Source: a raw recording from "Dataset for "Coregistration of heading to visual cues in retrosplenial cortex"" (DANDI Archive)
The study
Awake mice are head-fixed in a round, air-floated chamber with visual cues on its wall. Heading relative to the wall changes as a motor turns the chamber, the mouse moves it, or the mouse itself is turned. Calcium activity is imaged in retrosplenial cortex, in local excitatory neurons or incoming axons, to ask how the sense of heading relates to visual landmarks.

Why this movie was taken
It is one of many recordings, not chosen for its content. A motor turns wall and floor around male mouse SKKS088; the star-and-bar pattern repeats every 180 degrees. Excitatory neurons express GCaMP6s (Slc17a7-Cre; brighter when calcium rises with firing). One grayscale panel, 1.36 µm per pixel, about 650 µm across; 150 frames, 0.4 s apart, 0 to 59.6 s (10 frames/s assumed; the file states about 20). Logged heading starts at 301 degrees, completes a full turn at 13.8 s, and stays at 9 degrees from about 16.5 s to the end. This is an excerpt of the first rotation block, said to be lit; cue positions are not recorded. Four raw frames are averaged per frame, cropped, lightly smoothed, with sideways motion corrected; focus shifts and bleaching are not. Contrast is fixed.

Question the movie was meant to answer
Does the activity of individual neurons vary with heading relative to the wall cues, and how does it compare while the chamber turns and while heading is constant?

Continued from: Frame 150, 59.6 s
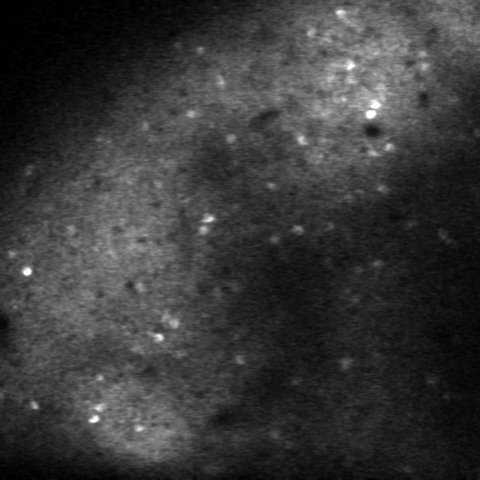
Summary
Excitatory retrosplenial neurons, which in other work combine landmark vision with head-direction input, were active as a sparse, constantly changing set. During rotation, GCaMP6s signal passed between somata in episodes lasting seconds: the two brightest starting cells faded over the first 5 s as neighbours rose, then recovered near 7 s. About two dozen cells switched on together at 8.8 s, the population quieted by 12.8 s, and it recovered from about 13.2 s. A broad burst from 15.6 s held until about 16.4 s and subsided just after the stop, near 16.5 s.

Turnover continued at fixed heading. Activity reached a deep lull near 21.6 s, and a largely different set emerged by 27.6 s. Widespread rises at 29.2, 40.4, 47.6, 49.6, 51.2, 52.8 and 54.4 s, with smaller ones such as 43.2 s, involved somata and neuropil. Neuropil fell back within about a second, while somata decayed more slowly, as expected of GCaMP6s. Vessels and cell shadows kept their contrast, so no large focus shift is evident. Internal state, running or ongoing network activity probably drove much of this.

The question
The movie answers this partly. Individual neurons clearly change activity while heading changes (0 to about 16.4 s), but whether heading causes this is unresolved with little more than one turn. There is one suggestive half-turn repeat: 19 of 26 cells that switched on at 8.8 s did so again at 15.2 to 16.0 s, 182 degrees later. But only 3 of them joined at 2.0 s, when heading matched 15.6 s, and the population as a whole showed no half-turn or full-turn repeat.

From about 16.5 to 59.6 s heading was constant, yet cells still exchanged activity: compare 29.2, 40.4 and 59.6 s. Both periods contain staggered episodes and shared rises, but their amount differs. By one criterion applied to 150 sites, about 25 to 48 were active at a time during rotation, 7 at 20 to 23 s, 12 at 23 to 29 s, and 34 after 47 s. Heading, rotation and elapsed time changed together, so the drop cannot be assigned to stopping. Heading may tune some cells; it cannot explain the stationary turnover. Another recording of the same field, at one heading throughout, also shows changing cells and frequent shared rises.

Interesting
1. Shared rises recur without cue motion, first 3 to 11 s apart and then every 1.6 to 2 s from 47.6 to 54.4 s (half that if the file's frame rate is right). They could reflect arousal, movement or recurrent network activity. I am fairly confident that much of the firing is shared, less so of its cause; a small axial movement is not excluded. Pupil and running records, plus an activity-independent second fluorophore to track focus, would test this.

2. The lateral-edge soma dips near 4, 12 and 22 s, then switches on at 23.6 s and stays bright to the end, while the soma above it comes and goes. It could fire persistently or receive different input; its dips argue against fixed high expression alone. The difference is clear; its cause is not. Electrical recording with imaging, or inferred spikes over long sessions, would help.

3. Two somata beside the round vessel, not evident at 0 or 15.6 s, are prominent at 40.4 and 59.6 s, whereas two edge-column cells show the reverse, and the star-shaped soma is active only in between, fading by 48 s. This could be slow ensemble replacement, an effect of stopping, or axial drift; persisting vessels and dark cell shadows make drift less likely as the whole explanation. Confidence is moderate; repeated rotation and rest blocks with depth tracking would separate these.

